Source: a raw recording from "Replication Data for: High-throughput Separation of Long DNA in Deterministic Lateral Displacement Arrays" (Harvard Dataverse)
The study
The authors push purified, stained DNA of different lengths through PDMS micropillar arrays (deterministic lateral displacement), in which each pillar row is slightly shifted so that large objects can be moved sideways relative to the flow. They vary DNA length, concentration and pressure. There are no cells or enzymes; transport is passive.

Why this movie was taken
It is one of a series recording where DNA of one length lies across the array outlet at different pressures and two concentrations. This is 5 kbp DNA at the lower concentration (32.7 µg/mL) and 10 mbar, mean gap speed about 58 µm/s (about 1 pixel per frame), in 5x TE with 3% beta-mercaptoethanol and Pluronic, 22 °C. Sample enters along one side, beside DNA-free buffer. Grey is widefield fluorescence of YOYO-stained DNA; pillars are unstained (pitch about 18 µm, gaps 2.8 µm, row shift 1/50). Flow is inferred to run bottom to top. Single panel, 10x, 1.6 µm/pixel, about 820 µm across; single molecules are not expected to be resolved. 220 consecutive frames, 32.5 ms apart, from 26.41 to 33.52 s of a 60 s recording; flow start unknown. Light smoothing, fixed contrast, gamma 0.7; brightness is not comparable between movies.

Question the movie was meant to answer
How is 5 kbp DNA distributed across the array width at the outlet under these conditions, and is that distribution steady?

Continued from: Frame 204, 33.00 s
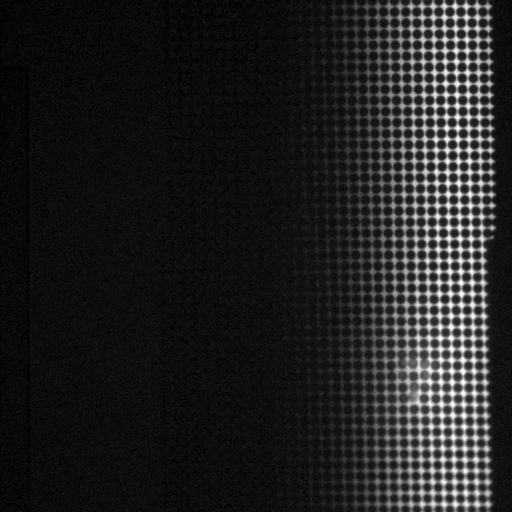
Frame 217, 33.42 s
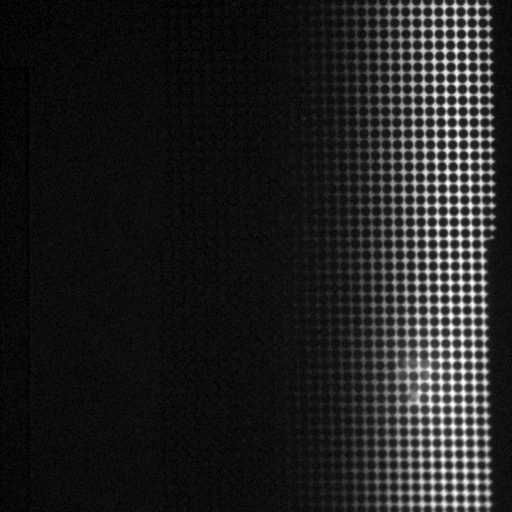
The DNA stream holds its distribution for a final 0.42 s: the wall-side plateau, graded flank, nearly empty far half and hazy patch show no visible change. Over the 7 s followed, fluid advanced perhaps 140 µm, about eight rows, so the pattern survived repeated replacement by upstream DNA.

Most 5 kbp DNA therefore leaves beside one wall in a steady profile, without a separate displaced band. Coils near 0.2 µm in radius of gyration probably mostly zigzag, while diffusion and dispersion shape the flank, whose standard deviation stays near 60 µm once the display's gamma is undone. In a companion recording at 2000 mbar the same DNA ends sharply about 115 µm from the wall, as expected if slow flow gives coils time to spread. Weak bumping cannot be excluded without the inlet profile.

The probable aggregate advances another 19 µm and is about to leave view. Compared gap by gap, it has moved about 7 µm away from the DNA-side wall in 300 µm of travel, just as the columns lean, over roughly 18 rows. One zigzag is expected only about every 50 rows, so its mode stays unresolved.

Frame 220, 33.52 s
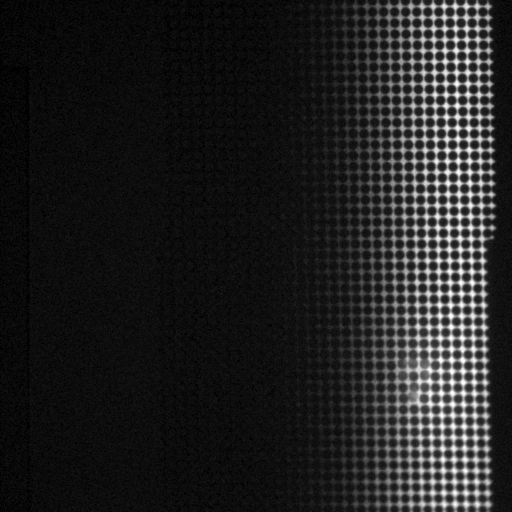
The DNA stream does not visibly change over this last 0.10 s. The plateau beside the wall, the graded flank, the nearly empty far half and the hazy patch all hold. Little could change so quickly: at a mean advance near 20 µm/s, fluid moves only about 2 µm, and a coil diffuses about 0.6 µm sideways, both far less than the pillar pitch. The interval therefore adds almost nothing to the case for steadiness, which rests on the whole 7 s and on the stream's similar profile along the field.

The first probable aggregate leaves view downstream. The second, barely above noise, lies well upstream in the DNA-poor half, where it entered near 28.7 s, and advances only 1 to 2 µm here, having picked up speed again after its long slow spell. It is again about 400 µm from the DNA-side wall, in the same lane between columns that the first particle used. This hints that rare particles, perhaps aggregates, share a lane set upstream, but whether bumping or their point of entry put them there remains unresolved.

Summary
Pressure carries stained 5 kbp DNA through the pillar gaps. The coils, roughly 0.2 µm in radius of gyration, lie below the estimated critical diameter of about 0.6 µm, so they probably mostly zigzag with the mean flow while diffusion and dispersion blur the stream's edge. From 26.41 to 33.52 s the DNA kept one distribution across an array about 525 µm wide: strongest within about 100 µm of one wall, half as strong at about 150 µm, and almost absent from the far half. Fluid probably advanced about eight pillar rows, so upstream DNA repeatedly replaced what left without changing the pattern.

A faint particle, perhaps an aggregate, moved through the DNA-poor half for almost the whole movie, about 330 µm at a mean near 46 µm/s. It sped up to about 85 µm/s beside each row and slowed to about 30 µm/s between rows, as expected for squeezing through gaps. It kept to one lane, leaning about 7 µm away from the DNA-side wall with the columns over some 18 rows. A bumped particle would do this, but so would most zigzagging ones over so few rows. A hazy patch stayed on the same pillars throughout.

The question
The movie answers this partly. Where the DNA lies is clear: the frames at 26.41, 28.16, 30.01, 31.90 and 33.52 s all show it concentrated beside one wall, with a smooth flank and no separate displaced band. The half-height position is steady to about half a micrometre and the plateau signal to about 1 percent for 7 s, and the similar shape along the field suggests a uniform supply for perhaps 40 s, judged from an estimated mean flow speed. The stream's edge does not follow the tilted columns, which would shift it about 16 µm across the field, so the bulk is not fully bumped. In a companion recording at 2000 mbar the stream ends sharply about 115 µm from the wall, which fits spreading by diffusion at slow flow. Unknown illumination prevents reading true concentrations, slower drift cannot be excluded, and without the inlet profile weak bumping cannot be separated from diffusion.

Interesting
1. DNA lies over or inside several pillars about 120 µm from the wall. Its signal flickers and is renewed within a few tenths of a second, while intact pillars stay constant. The same pillars light up at tenfold higher DNA concentration, in proportion to the DNA around them, but not at 2000 mbar, where gaps on its outer side hold no DNA. DNA solution seeping past damaged or poorly sealed pillars is therefore more likely than adsorbed DNA. Confidence is moderate. Focusing through the depth and flushing with buffer would test this.

2. Two faint particles used the same lane about 400 µm from the DNA-side wall, some 115 µm from the opposite wall. The second entered near 28.7 s and then slowed for over two seconds. They may be aggregates larger than the critical size, bumped there upstream, or contamination in the buffer. Confidence is low with only two. Tracking particles from the inlet over more than 50 rows, and running dyed buffer without DNA, would separate these.

3. DNA signal peaks 50 to 70 µm in from the wall and dips beside it. The same outlet at 2000 mbar shows no such dip, so uneven light alone is an unlikely cause. Occasional bumping might open a DNA-poor margin at slow flow, but slow or disturbed flow along the wall could mimic it. Confidence is moderate that the dip is real, low about its cause. A small-dye control, ideally with an array of reversed tilt, would test it.

